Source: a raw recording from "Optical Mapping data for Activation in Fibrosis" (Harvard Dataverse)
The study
Voltage-dye optical mapping of paced atria from 7 animals (3 control, 4 with a history of persistent atrial fibrillation), each paced from four sites.

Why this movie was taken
It is one recording of that collection: control animal G19011, left atrial roof (epicardium) of an isolated, perfused goat heart, paced from the "top" electrode (aortic side; may not match the screen side). Dye di-4-ANEPPS; blebbistatin suppresses contraction. Left: raw fluorescence. Right: same field, -dF/F against the first 40 ms, black -0.5% to white 5.1%, brighter = depolarised, lightly Gaussian-smoothed. Protocol: S1 train every 500-600 ms, then one premature S2 (listed coupling 220 ms, unverified). Stimulus instants are not given; the authors' analysis windows from movie start are S1 61-161 ms (3.950-4.050 s) and S2 281-361 ms (4.170-4.250 s). Field 17 x 17 mm, 85 µm per movie pixel; 500 frames, 1.98 ms each (6 camera frames averaged), an excerpt covering 3.889-4.879 s of 6 s. Fixed contrast; drift and motion uncorrected, dim areas noisy. The record warns of probable glare or motion artefacts near a bright spot in this animal.

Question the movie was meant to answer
When, where and in what direction does the voltage signal change across the field around the S1 and S2 beats, and afterwards?

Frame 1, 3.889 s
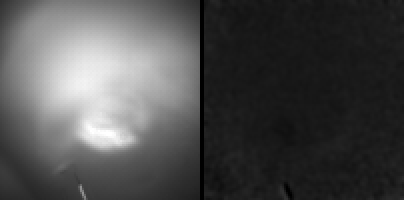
The left atrial roof is a sheet of electrically coupled myocytes, seen here from the epicardium of a goat heart without atrial fibrillation. In atrial muscle generally, a stimulus opens sodium channels, and current through gap junctions brings neighbouring cells to threshold, so a wave spreads, usually faster along fibres than across them. Calcium current sustains each action potential, potassium currents end it, and sodium channels must recover before the cells can fire again. The experiment tests this twice: a regular S1 beat meets rested tissue, then a premature S2 arrives when recovery may be incomplete, which could slow or block conduction. Di-4-ANEPPS in the membranes reports depolarisation as a fractional fall in fluorescence, while blebbistatin uncouples contraction so the shape of the signal mostly follows voltage.

At this moment the myocytes are probably at rest, between paced beats: the voltage signal is low and nearly even across the roof, with no wavefront. Because this frame belongs to the 40 ms reference period, that evenness is partly built in and cannot give absolute membrane potential. The thin line at the field's edge, perhaps an electrode wire, and the intense patch of raw fluorescence mark places where motion or glare could mimic voltage.

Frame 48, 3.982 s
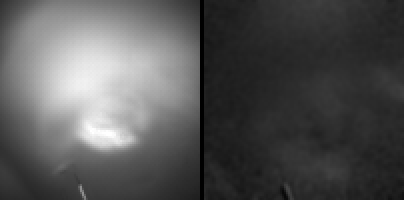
The atrial myocytes probably stayed at rest for most of this interval and are now beginning to depolarise with the S1 beat. The signal stayed low through about 3.972 s, with only faint flicker around the intense raw-fluorescence patch, then rose weakly across almost the whole roof by 3.982 s, inside the authors' S1 window. This supports the earlier reading of a diastolic pause.

The rise comes first, from about 3.976 s, in two separate areas: beside the intense patch on the wire side and at the opposite edge of the field. One lateral edge follows within a few milliseconds. No sharp front links them, so neither origin nor direction can be assigned yet. The early foot is slow and shallow, which fits light from muscle already excited at depth or just outside the field: in rabbit ventricle, sampling through the wall and sideways scatter stretch an optical upstroke to 10-14 ms when the cells themselves take 1-3 ms (PMC4400155). A common shift in illumination could contribute; a continued climb to full amplitude would favour depolarisation.

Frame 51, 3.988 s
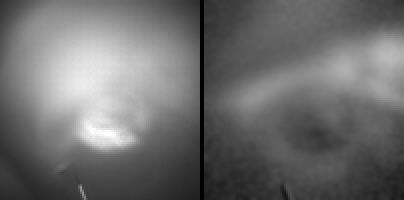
The S1 beat is now clearly exciting the roof. Over about 6 ms the myocytes swing from a faint foot to a steep upstroke, as expected when sodium channels open in rested tissue. The lateral edge now overtakes the other early areas: a patch there strengthens by 3.984 s and is near its peak by 3.988 s. By 3.986 s a faint band reaches most of the way across the roof, arching past the intense patch on the side away from the wire, and by 3.988 s it is strong, brightest near that lateral edge. So local a climb makes a common illumination shift an unlikely main cause.

The band covers nearly 15 mm in 2-4 ms, too fast for one wave running along it at about 1 m/s. More probably, a broad front meets this strip almost at once, or a deeper fast bundle feeds it at several points. Muscle between the patch and the wire looks dim but is not late: it has already made about two-thirds of its own small rise, more than the band has. Its slow, shallow upstroke, like the weak signal over the intense patch, probably reflects glare or light gathered from deeper muscle.

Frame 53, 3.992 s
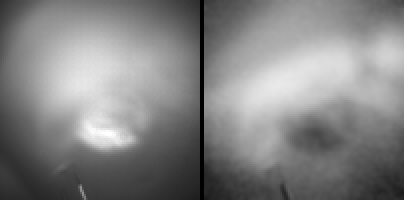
The S1 wave now recruits myocytes on both sides of the first-excited band. Within 4 ms the band roughly doubles in width and climbs to a strong signal, while a broad, softer rise spreads into the roof beyond it, away from the wire. On the other side, excitation rounds the intense patch at the end far from the leading lateral edge and nears the wire: there the half-rise point moves through about 3.5 mm in 2 ms, an apparent 1.8 m/s. Atrial action potentials far outlast this interval, so a front sweeping through from one side would have left depolarised muscle behind it. Growth both ways therefore weakens that idea and favours a broad or deep arrival near the band; scattered light exaggerates the speed.

The leading lateral patch gains more slowly, its upstroke nearly complete, and the band now outshines it. Muscle between the patch and the wire, and the intense patch itself, have also almost finished their small rises, so glare or diluted signal explains their dimness better than late activation. Only a strip beyond a dark groove at the wire-side corner has yet to fire.

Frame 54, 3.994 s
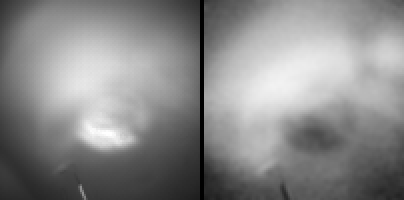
The S1 wave is now completing its upstroke in the roof on the side away from the wire. In one 2 ms frame the myocytes just beyond the early band climb from a soft rise to a strong signal. Much of this is cells brightening in place rather than a front passing: muscle 2-4 mm beyond the band reaches half its own rise only about 1-1.5 ms after it, an apparent speed of roughly 1.5-3 m/s depending on the level chosen, too fast to read as simple surface conduction. Rapid recruitment still fits strong sodium current in rested, well-coupled muscle. The band's core gains only a little, so its cells are probably nearing the end of their upstroke, and the leading lateral patch has levelled off.

Excitation also strengthens in the muscle past the far end of the intense patch, reaching the wire's tip, where a thin bright streak probably reflects motion or glare at an edge. The far corner of the roof and the muscle nearest the wire stay dim, but both are close to their own peaks, so their signal is small rather than late. The strip beyond the groove at the wire-side corner is the one part not yet excited.

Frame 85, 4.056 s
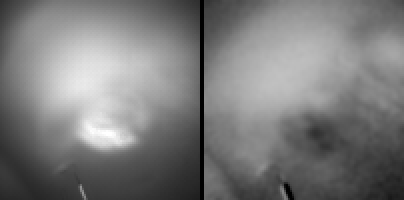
The S1 wave has finished crossing the roof, and the myocytes are now in early repolarisation, still well above baseline. The last clear recruitment is at the wire-side corner, where the strip beyond a dark groove fires sharply between about 4.002 and 4.010 s, some 17 ms after the band. So quick and complete a rise is probably late-activated muscle, perhaps reached by a longer path around the groove. The early band and its far flank fade together, faster until about 4.014 s and then slowly, an early notch followed by a short plateau. In atrial myocytes, potassium currents usually begin this decline while L-type calcium current slows it. No sharp repolarisation front appears, but by 4.056 s the lateral edge has lost somewhat more of its signal than the band or far flank.

The intense patch stays weak, as glare or diluted signal would predict, and the far corner also never brightens much, as low signal amplitude would predict.

From about 4.036 s, fine parallel streaks appear beside the leading lateral edge, and the wire gains paired bright and dark edges. The tissue is probably shifting slightly, by some tens of micrometres at most, perhaps through residual contraction despite blebbistatin, so local repolarisation timing there is unreliable.

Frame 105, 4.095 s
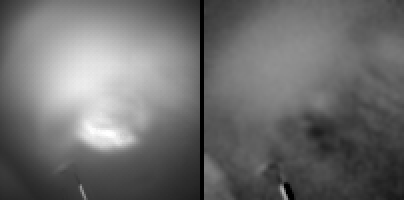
The roof myocytes keep repolarising after S1, nearly but not exactly together. The broad band that fired early fades steadily and still holds about 70% of its 4.056 s signal by 4.095 s, about 107 ms after its upstroke. The order is graded: the lateral edge and the muscle rounding the patch have lost about half their peak or slightly more, the band a little less, and the far flank and far corner still hold about 60%. That fits near-simultaneous activation followed by action potentials of modestly different length, with electrical coupling smoothing cell-to-cell differences; motion near the lateral edge could exaggerate it. Underneath, waning calcium current is probably yielding to delayed-rectifier potassium current. Many sodium channels are probably still inactivated, so the tissue is likely refractory; the S2 window opens about 75 ms from now.

The strip beyond the groove at the wire-side corner holds almost all its signal while its neighbours fade. Its late start explains only part of this, so slight displacement of that edge probably props the signal up. The parallel streaks near the lateral edge also extend as voltage falls, consistent with continued slight displacement of textured tissue.

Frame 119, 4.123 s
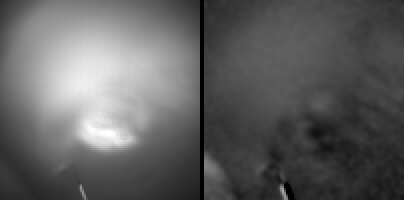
The roof myocytes are now well into late repolarisation. The band that fired early loses about 40% of its remaining signal in 28 ms, leaving roughly 40% of its 4.056 s level about 135 ms after the upstroke. The fall is steady, and the band's contrast with its flanks shrinks as they dim. Recovery is again slightly graded: the lateral patch passed its half-way point about 5 ms before the band, and the far flank about 7 ms after it. Delayed-rectifier current probably still drives the decline, with inward-rectifier (IK1) current gaining as cells near rest. Sodium channels should begin recovering at these voltages, so excitability may be returning before the S2 window opens in about 47 ms, but only S2 can test that.

The strip beyond the groove fades by only about a fifth, as late-activated muscle with some displacement added would do. The streaks near the lateral edge, which had been extending, now soften, as if that tissue were settling back. The intense patch and the paired edges at the wire persist, so neither gives a trustworthy voltage signal.

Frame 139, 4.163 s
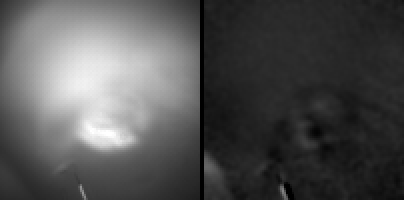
The roof myocytes have almost completed S1 repolarisation, ready or nearly ready for the premature beat. Their voltage signal keeps falling everywhere, more slowly after about 4.149 s. By 4.163 s, some 175 ms after the upstroke, the early band has nearly merged with its flanks and holds about a tenth of its peak. This slowing tail is expected as IK1 brings cells toward the potassium equilibrium potential and little driving force remains. The graded order seen at mid-repolarisation has closed up, so differences in action potential duration here are probably limited to some 10-20 ms.

No S2 upstroke is visible yet, just before the authors' window opens. Most sodium channels have probably recovered, but the signal cannot show channel availability, and drift could hide a small residual depolarisation.

The strip beyond the groove now dims noticeably but remains the brightest part of the field, as late-activated muscle with some displacement added would do. The streaks at the lateral edge fade further, while the mottling around the intense patch persists, consistent with tissue slightly displaced from its reference position.

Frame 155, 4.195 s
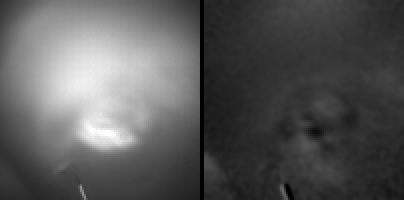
The premature S2 beat is now probably beginning to excite the roof. The myocytes sit near rest through about 4.185 s; by 4.189 s a faint rise appears in the muscle between the intense patch and the wire, and by 4.195 s the signal lifts weakly over most of the roof. It is strongest in the three areas that led the S1 foot: beside the patch on the wire side, at the opposite edge, and at one lateral edge. This repeated pattern suggests that S2 enters by much the same route, perhaps through deeper fibres, and argues against random flicker.

The foot follows S1's by roughly 210 ms, close to the listed coupling, so no large delay is evident. Enough sodium channels have probably recovered to begin a response, but a full upstroke and its speed remain to be seen.

The strip beyond the groove fades further, consistent with a motion artefact or delayed signal subsiding. Settling tissue could contribute to the rise near the patch, but less easily at the far edges.

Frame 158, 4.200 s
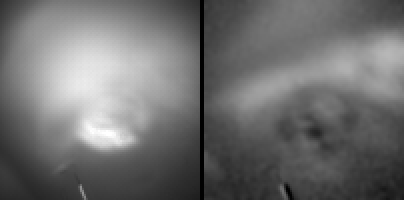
The premature S2 beat has captured the roof: its faint foot has become a steep upstroke, so enough sodium channels recovered after S1 to fire these myocytes again. At 4.197 s the lateral edge leads, first in its muscle nearer the wire. By 4.198 s a band arches past the intense patch on the side away from the wire, and by 4.200 s it is strong along most of its length, brightest at the lateral edge.

This nearly repeats S1's early pattern, about 212 ms later, and the climb from foot to band again takes about 5-6 ms. Entry by the same route therefore looks likely, set by fibre architecture or a deeper bundle, with no obvious slowing or block so far, though 2 ms frames could miss a modest delay.

At the lateral edge, peak brightness shifts about 2 mm away from the wire in 3-4 ms. That could be local spread or unequal upstrokes. Beyond the band the roof rises only softly. Muscle between the patch and the wire looks dim, yet it is already further through its own small rise than the band, as after S1.

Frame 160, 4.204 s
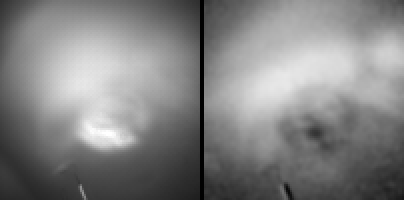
The S2 wave now recruits myocytes on both sides of the early band, much as S1 did at the same stage about 212 ms earlier. Within 4 ms the band roughly doubles in width and becomes the strongest signal on the roof, while muscle beyond it, away from the wire, climbs from a soft rise to a moderate one.

Excitation also rounds the intense patch at the end far from the lateral edge and nears the wire's tip, but more slowly than before. The half-rise point moves at an apparent 1.1 m/s here, against about 1.8 m/s after S1, and this muscle is about three-quarters risen when it was about 85% risen at the matching moment of S1. Incomplete sodium-channel recovery probably slows this path modestly, though blurred upstrokes leave the true speeds uncertain; no block is visible.

The lateral patch gains little more, suggesting its upstroke is nearly complete. Muscle between the patch and the wire and the far corner are dim but almost fully risen. The patch's core stays dark, as glare or displaced tissue would predict.

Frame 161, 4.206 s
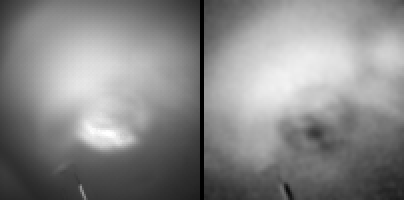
The S2 wave is now completing its upstroke in the roof away from the wire. In one 2 ms frame, the myocytes beyond the early band climb from a moderate to a strong signal, and S1 made nearly the same step at the same stage, about 211-212 ms earlier. On this side the delay from band to far flank matches S1's to within a fraction of a millisecond, so sodium current and gap-junction coupling probably support the premature response as well as the regular one. Cells brightening in place account for much of the step, so it gives no reliable surface velocity.

The band's core gains only a little, so its cells are probably finishing their upstroke, while the lateral patch has levelled off. Muscle past the far end of the intense patch also strengthens toward the wire's tip, trailing its S1 schedule by about 1 ms. The flank facing the patch hardly moves, and the patch's core stays dark, as after S1, which fits a fixed artefact better than rate-dependent block. The far corner and the muscle near the wire remain weak but have reached their own peaks; only the strip beyond the groove is still unexcited.

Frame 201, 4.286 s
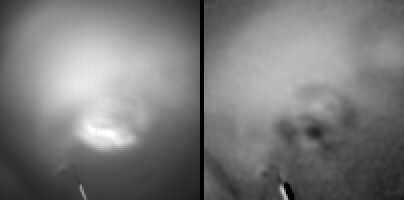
The S2 wave has passed, and the roof myocytes are repolarising. Its last recruit is the strip beyond the groove, which fires sharply between about 4.217 and 4.226 s, some 21 ms after the band, where S1 took about 17 ms. So sharp a rise repeated in both beats is probably late-activated muscle, and its extra 4 ms suggests that the premature beat slows on the way there; the paired edges at the wire, strong again by about 4.260 s, show that motion follows the beat too.

The early band and its far flank fade gradually from 4.220 s, keeping about three-quarters or more of their 4.206 s signal about 86 ms after the upstroke. Waning calcium current and growing delayed-rectifier current probably drive this fall. Premature atrial action potentials are often shorter, but the band holds slightly more signal here than it did at the same delay after S1.

The lateral edge, which fired first, keeps only about 60-65%. Its lead of a few milliseconds seems too small to explain that, so its action potentials may be shorter. The fine streaks seen there after S1 are not evident, though drift could still contribute. The far corner stays weak, and no further activation appears.

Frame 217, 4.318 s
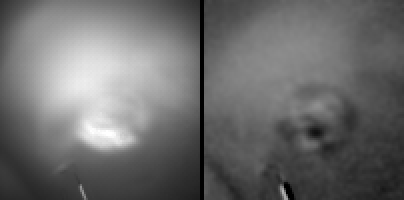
The roof myocytes are moving into the steeper, later part of S2 repolarisation. In 32 ms the early band loses roughly a third of its remaining signal, steadily, and its far flank falls with it, so the muscle grows more even. About 118 ms after the upstroke, delayed-rectifier potassium current is probably outweighing the waning calcium current, with many sodium channels still inactivated. The band has just over half its peak left, slightly more than S1 left at this stage, so the premature action potential is not shortened there.

The lateral edge that fired first now nearly blends into its surroundings while the band stays brighter. It has lost about 60% of its own peak against the band's 47%, so a smaller optical signal alone does not explain it. Recovery is graded across the field: the lateral edge passed half repolarisation about 16 ms or more before the band, and the far flank is following the band by about 5 ms. Regional differences in potassium current could produce this, though drift and motion blur the exact figures.

The ring and dark core at the intense patch stand out more as voltage falls, and the wire's paired edges persist, as slight tissue displacement would predict. No new activation appears.

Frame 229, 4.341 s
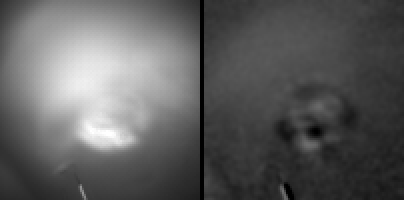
The roof myocytes are now in the fastest part of S2 repolarisation. The early band loses about half its remaining signal in 23 ms, falling steadily, and its flanks dim until little contrast is left. The graded order continues: the lateral edge is down to about a fifth of its peak, the band to about a quarter and the far flank to about a third. Delayed-rectifier potassium current is probably still the main drive, with IK1 joining as cells near rest and sodium channels starting to recover.

About 141 ms after its upstroke, the band holds the same signal as at that delay after S1. Its premature action potential is therefore not measurably shorter, whereas the lateral edge holds less than it did after S1 and may have shortened modestly, although S2 started before S1's signal was fully back at baseline.

The strip beyond the groove fades much more readily than after S1, when it held its signal at this stage. The upstrokes match but the declines do not, which suggests that motion distorts its repolarisation. Around the intense patch, dark margins develop unevenly against the falling roof, which a uniform voltage fall cannot explain and slight tissue displacement could. No new activation appears.

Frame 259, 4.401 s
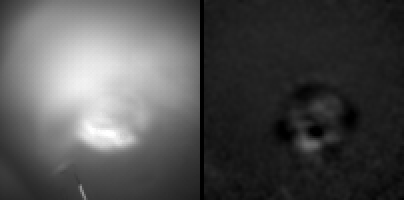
The roof myocytes complete S2 repolarisation and return close to rest. Their signal falls quickly until about 4.371 s, then flattens, and by 4.401 s, some 200 ms after the upstroke, the early band has merged with its flanks near the reference level. The slow tail fits IK1 holding cells near the potassium equilibrium potential as driving force runs out, and the regional differences of mid-repolarisation have closed up. The band's tail matches S1's at equal delays of 160 and 180 ms, so shortening of the premature action potential is not evident there, within drift and sampling limits. No re-entrant or spontaneous wave follows.

The wire's paired edges largely vanish by 4.371 s, so tissue there has probably relaxed back into place. The ring at the intense patch persists and its dark margins deepen, suggesting lasting local displacement or glare rather than voltage. The strip beyond the groove fades to baseline by about 4.401 s, as late-activated muscle would, though displacement can still distort its timing.

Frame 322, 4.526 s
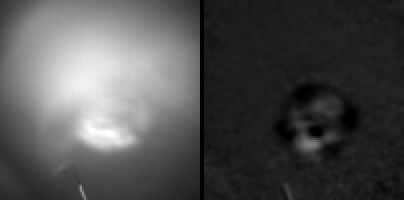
The roof myocytes stay at rest: from 4.401 to 4.526 s, up to about 325 ms after the S2 upstroke, their voltage signal remains flat near the reference level, with no foot, wavefront or late depolarisation. IK1 probably holds the cells near the potassium equilibrium potential while sodium channels complete their recovery. The premature beat has therefore set off no visible re-entry or triggered activity here, as expected of well-coupled control atrium whose regions recovered within a few tens of milliseconds of each other.

What moves is probably mechanical. The wire's paired edges return by 4.421 s, are strong around 4.443-4.464 s and nearly vanish by 4.504 s, while the corner beyond the groove dips below reference and recovers. With no roof activation, neighbouring ventricle or perfusion pressure may be tugging the tissue. The relaxation at the wire after S2 was therefore brief, and motion alone can alter the strip's signal slightly, by far less than its upstroke in either beat. The ring at the intense patch persists without any beat.

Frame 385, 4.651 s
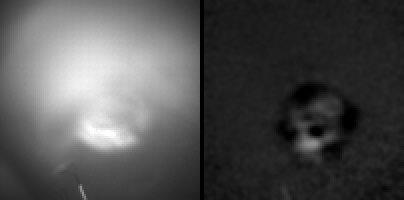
The roof myocytes remain at rest, now about 450 ms after the S2 upstroke. The voltage signal stays flat and even near the reference level, with no foot, wavefront or late depolarisation. This quiet stretch is longer than the 212 ms between the two beats, so sodium channels have probably recovered fully and the muscle should be excitable. The lack of activity therefore more likely means that no stimulus or spontaneous wave reaches this field than that the cells cannot fire. Slow drift could still mask a very small change in resting potential.

The clearest quick change is at the wire, whose bright edge strengthens briefly at 4.548 s, fades by 4.587 s and then stays faint. With no accompanying roof activation, this fits a small tug on the tissue that then relaxes. The bright part of the ring at the intense patch gains slowly and steadily while its surroundings do not, supporting a creeping offset from the reference position, or glare, over any ongoing electrical activity.

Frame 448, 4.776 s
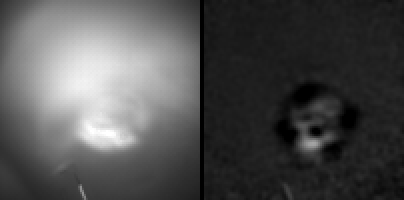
The roof myocytes remain at rest, now about 575 ms after the S2 upstroke. Their voltage signal stays flat and even near the reference level, with no foot, wavefront or late depolarisation. They fired again after only 212 ms earlier, so they should be fully excitable and are probably just waiting for a stimulus. S1 beats are listed every 500-600 ms, yet nothing followed S1 at that spacing, which fits S2 ending the train. Counted from S2 instead, a restarted train could be almost due, though the protocol may include a longer pause. No sinus beat has reached the roof either; in other hearts, rapid pacing briefly suppresses the sinus node, but this movie cannot test that.

The bright part of the ring at the intense patch strengthens very slightly, and the wire's edge is a little clearer by 4.776 s. With surrounding muscle silent, slow tissue drift explains both better than voltage.

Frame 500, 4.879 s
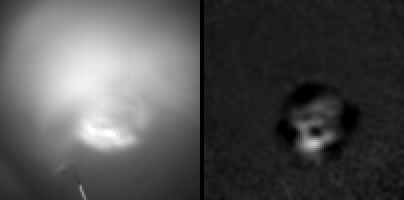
The roof myocytes stay at rest to the end of the excerpt, about 680 ms after the S2 upstroke. Their voltage signal remains flat and even, with no foot or wavefront. I suggested that a restarted train might be almost due, but this silence exceeds 500-600 ms counted from S2, so a longer pause or the end of pacing is more likely. No spontaneous beat reaches the field either.

The bright part of the ring at the intense patch keeps strengthening slowly while its surroundings stay dark, and the wire's edge fades after about 4.810 s. Neither change spreads into nearby muscle, so slow displacement or glare remains likelier than depolarisation.

Across the movie, this control roof fired twice, about 212 ms apart, along nearly the same early band and then outward, with no visible block. The premature beat kept S1's timing over most of the roof but ran late by 1-1.5 ms around the intense patch toward the wire's tip and by about 4 ms at the strip beyond the groove. Recovery followed the same order each time, lateral edge first and far side last. Sodium channels and coupling therefore had enough reserve for the premature beat, with only modest, local slowing.

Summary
The left atrial roof is a sheet of electrically coupled myocytes. Sodium current fires each cell, gap junctions pass excitation on, calcium current sustains the action potential, and potassium currents end it. That scheme comes from other work; di-4-ANEPPS shows here only the resulting voltage change.

The myocytes rested until about 3.975 s. S1 produced a weak foot by 3.982 s, a band of early activation by 3.986-3.988 s, and spread outward from it by 3.994 s; a strip beyond a groove at the wire-side corner fired last, at 4.002-4.010 s. The roof then repolarised over 150-170 ms, nearing rest at about 4.16 s. S2 repeated the sequence about 212 ms later: foot at 4.189-4.195 s, band by 4.198-4.200 s, spread by 4.206 s, strip at 4.217-4.226 s. Its repolarisation flattened at about 4.37-4.38 s, and the roof was near rest by 4.401 s.

The muscle then stayed electrically quiet until 4.879 s. Sodium channels had evidently recovered enough for the premature beat to capture, with modest local slowing, and no block, re-entry or triggered beat appeared. The persistent ring at the intense patch is probably displacement or glare.

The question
The movie answers this partly. Timing is clear: most of the roof reaches half its rise within about 5 ms, near 3.988 s for S1 and 4.199 s for S2, and nothing follows. In both beats a slow, shallow foot comes first beside the patch on the wire side and at the opposite edge. The lateral edge then leads the steep upstroke, a band arches past the intense patch on the side away from the wire, and excitation ends in the roof beyond the band, around the patch toward the wire's tip, and last in the strip. Muscle near the wire and in the far corner is dim, not late.

Repolarisation shows no sharp front but a graded order, lateral edge first and far side last, spread over roughly 10-15 ms after S1 and 20-30 ms after S2 (4.056-4.163 and 4.286-4.401 s).

The entry point, true direction and precise velocity remain uncertain: 2 ms sampling, scattered light and blurred upstrokes limit them, and most apparent speeds, about 1.5-5 m/s, are too high for simple surface conduction. The patch and the wire give unreliable voltage; the strip's upstroke is usable, its decline is not.

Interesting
First, nearly 15 mm of muscle joins the early band within 2-4 ms in both beats. A deeper fast bundle may feed it, or a broad front may meet it all at once; in human Bachmann's bundle, areas with apparent speeds above 1.7 m/s are likewise read as simultaneous activation (PMC8658171). I am moderately sure of the pattern, but not of its cause. Simultaneous endocardial mapping, pacing from the other sites and fibre histology could separate these.

Second, the premature beat slows only in places. It keeps S1's timing on the side away from the wire, but rounds the patch at an apparent 1.1 m/s instead of 1.8 m/s and reaches the strip about 21 ms after the band instead of 17 ms. Incomplete sodium-channel recovery along a longer or narrower path is likely. Confidence is moderate, since the sharp strip upstroke is hard to explain by motion, but the delays are only 0.5-2 frames. Faster mapping over a series of S2 couplings would test it.

Third, the band's S2 action potential is no shorter than S1's despite following after only 212 ms (about 119 and 115 ms at half repolarisation, equal later), while the lateral edge shortens by several milliseconds or more and recovers well before the band. Its myocytes may carry stronger potassium current. Confidence is low to moderate, because drift, motion and incomplete return to baseline affect the comparison, and streaks disturb the lateral edge after S1. Microelectrodes or motion-corrected ratiometric mapping, with potassium-channel measurements in both regions, would test it.

